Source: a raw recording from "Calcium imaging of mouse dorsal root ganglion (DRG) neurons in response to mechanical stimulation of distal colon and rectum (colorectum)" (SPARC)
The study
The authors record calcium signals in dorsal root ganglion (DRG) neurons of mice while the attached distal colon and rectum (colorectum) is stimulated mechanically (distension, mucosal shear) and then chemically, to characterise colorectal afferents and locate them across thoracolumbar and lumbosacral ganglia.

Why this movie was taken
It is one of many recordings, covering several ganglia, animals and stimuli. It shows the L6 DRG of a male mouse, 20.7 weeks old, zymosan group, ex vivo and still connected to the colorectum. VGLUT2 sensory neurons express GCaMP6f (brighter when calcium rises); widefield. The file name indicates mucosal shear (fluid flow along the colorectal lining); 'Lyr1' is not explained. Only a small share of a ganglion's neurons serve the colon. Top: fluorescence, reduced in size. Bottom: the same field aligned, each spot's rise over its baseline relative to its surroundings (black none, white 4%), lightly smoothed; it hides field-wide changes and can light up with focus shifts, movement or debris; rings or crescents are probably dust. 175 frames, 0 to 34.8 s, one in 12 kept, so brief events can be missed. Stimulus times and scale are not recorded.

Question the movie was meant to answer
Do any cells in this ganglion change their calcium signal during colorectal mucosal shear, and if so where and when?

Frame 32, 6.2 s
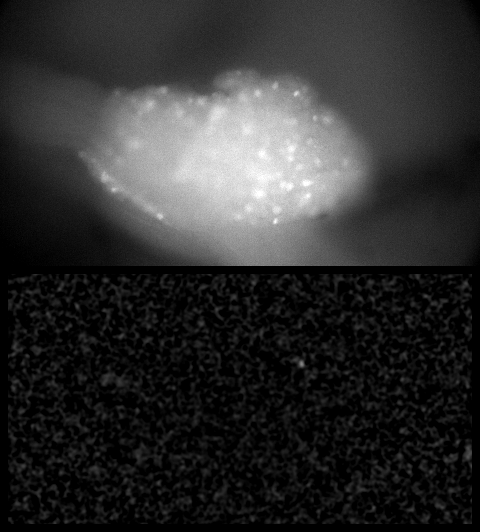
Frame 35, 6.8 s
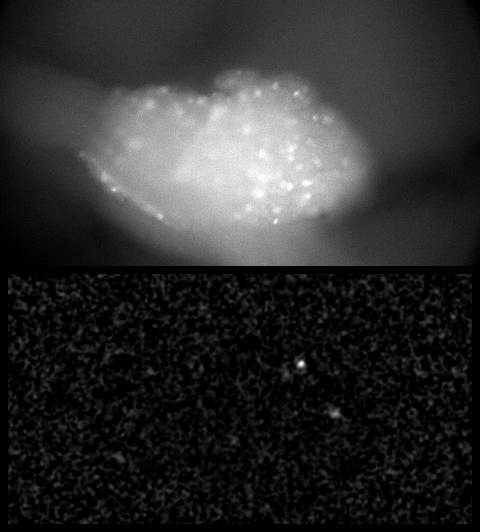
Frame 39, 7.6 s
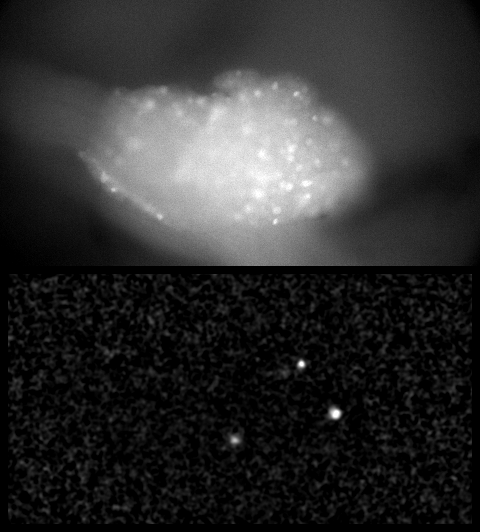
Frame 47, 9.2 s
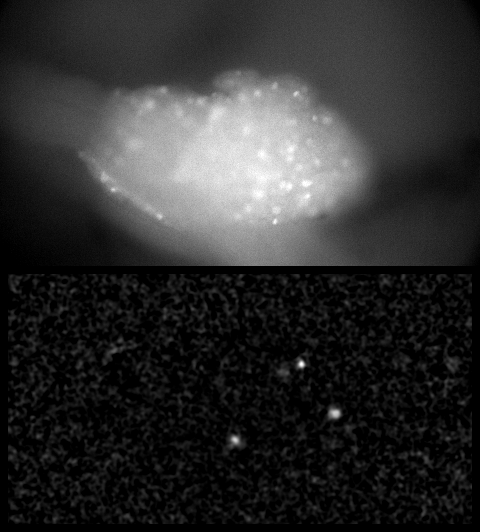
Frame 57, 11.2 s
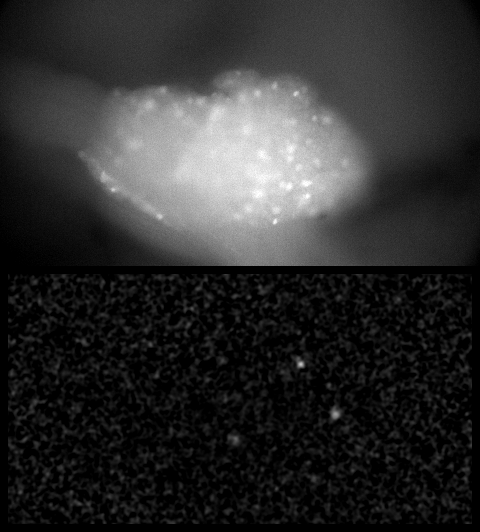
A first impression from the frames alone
A tonic L6 neuron is active almost exactly as long as the ganglion stays displaced. Seen: the ganglion is tugged sideways at 5.4-5.6 s, this cell rises from about 6.0 s, stays above baseline with fluctuations, and falls into the speckle by about 29.0 s after the ganglion springs back at 27.4-27.6 s. Known: GCaMP6f in DRG somata decays over about a second, so a level held for about 20 s probably needs continuing spikes. Inference: the displacement serves as an internal record of a stimulus lasting about 22 s, and the cell behaves like a slowly adapting colorectal afferent. The record lacks stimulus times, so this makes the file interpretable. The tug could itself stretch the nerve and drive the axon, which would give the same timing without mucosal sensing.

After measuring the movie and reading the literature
Gut-sensing neuron stays active throughout the stimulus
One nerve cell in a mouse L6 sensory ganglion stays active for about 21 seconds while the ganglion is held displaced, apparently by flow through the attached bowel, and the same spot lights up in four bouts in a bowel-stretch recording, as expected of an ordinary gut-stretch-sensing cell, although a direct pull on its nerve was not ruled out.

The cause is untested: there are no valve times, no pressure record and no nerve pull without flow. What is seen is timing, in one cell of six responding somata, in one animal.

The L6 ganglion is still until 5.4 s, jumps at 5.6 s, creeps, and springs most of the way back at 27.4-27.8 s. A dim soma on the upper right margin rises from 6.2 s to about 9%, stays up with fluctuations and one dip to 3.6%, and is back at baseline by about 29 s, decaying with a time constant of 0.87 s. With the window set by the displacement, it ranks first in the ganglion, 5.6% against 2.1% for the next site. The trace comes from the raw-fluorescence panel, not the processed one. Shifting the image moves the spot by at most 1.6% and blurring lowers it slightly, so movement or focus does not make it. Keeping one frame in 12 could hide spikes or gaps within the plateau, but not create 21 s of raised signal; continued firing is inferred.

In the same-plane distension movie the same spot shows four bouts of 3.2, 5.9, 5.1 and 5.5%, near baseline between them, spaced like the published four 5-s pressure steps. At another focal plane the repeat is weak: about 2% during shear, where at least three other sites fit the window, and about 1% during distension.

Does the tug drive the cell? The evidence leans against it but is mixed. Response size does not scale with displacement: bouts of 5-6% come with 0.3-0.4 px under distension, against 0.7-1.2 px in the shear plateau. In the main plateau the two are not positively correlated (r = -0.39), and the five other responders in the same displaced ganglion have other time courses, three staying on after release. But signed displacement does alternate with three of the four bouts, registration in those movies is unsteady, and image shift is not nerve tension.

The simplest reading is an afferent driven by the stimulus in the bowel, with movement a side-effect. Response to both flow and distension fits the muscular-mucosal class, 18.4% of L6 colorectal afferents in the same laboratory's survey (PMC6513768). Flow may also raise pressure, so a low-threshold muscular afferent would look alike; the responses are not graded and the first bout fades. The source paper calls such movement usual and corrects for it. Only this cell's time course beside the displacement is left as new. The first reader's observation is confirmed, the adapting-afferent reading is partly supported, and the finding is ordinary.

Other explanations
1. Traction on nerve or ganglion excites the axon: about 0.15. For: same timing in the main movie; signed displacement alternates with the bouts under distension. Against: amplitude does not scale with displacement across the two movies, the 0.6 s lag, 5 of 5 other responders in the same displaced ganglion with other time courses. Nerve tension was not measured.
2. Low-threshold muscular afferent answering pressure raised by flow, not shear itself: about 0.3 (inside the 0.75 for colorectal drive). For: it responds in the distension movie. Not separable without a pressure record.
3. Motion, focus or neighbour artefact: about 0.03 for the main movie. For the weak Lyr2 signals it is not excluded.
4. Coincidence, the best match being picked among 6 responders: about 0.05.

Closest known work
PMC6513768 (opened in part), the nearest: same lab, same stimuli and reporter; 791 afferents, 18.4% of L6 afferents muscular-mucosal (shear and distension), and GCaMP level stays raised at 8 Hz firing. Left as new: only this one cell's sustained time course alongside ganglion displacement.
PMC7991386 (opened): same method; movement treated as artefact.
PMC6288476 (opened passages): review; muscular/mucosal afferents are pelvic only, about 25% of mechanosensitive pelvic afferents; pelvic muscular afferents adapt slowly to maintained distension. Differs: literature review based on nerve recordings.
PMC3791392 (not opened, abstract opening): stretch-activated firing of spinal afferent endings in mouse colon.

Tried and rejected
Neighbour misregistration and defocus: rejected for the main movie. My earlier claim that activity and displacement dissociate in the distension and Lyr2 movies: narrowed, because fine registration flipped by about 0.4 px between frames, coarse registration still jumps (67 and 38 steps above 0.3 px), and the two methods disagree. The ranking of the target as top on/off site under distension (4.9%, next 2.2%) is partly circular, since the on-epochs were read from its own trace; the main-movie ranking is not. In Lyr2 shear the target is third (2.4%) behind sites at (215,163) and (219,278) (3.3 and 2.8%). The first specificity map used too tight a mask and left the target out. Search for traction-evoked firing found nothing relevant.

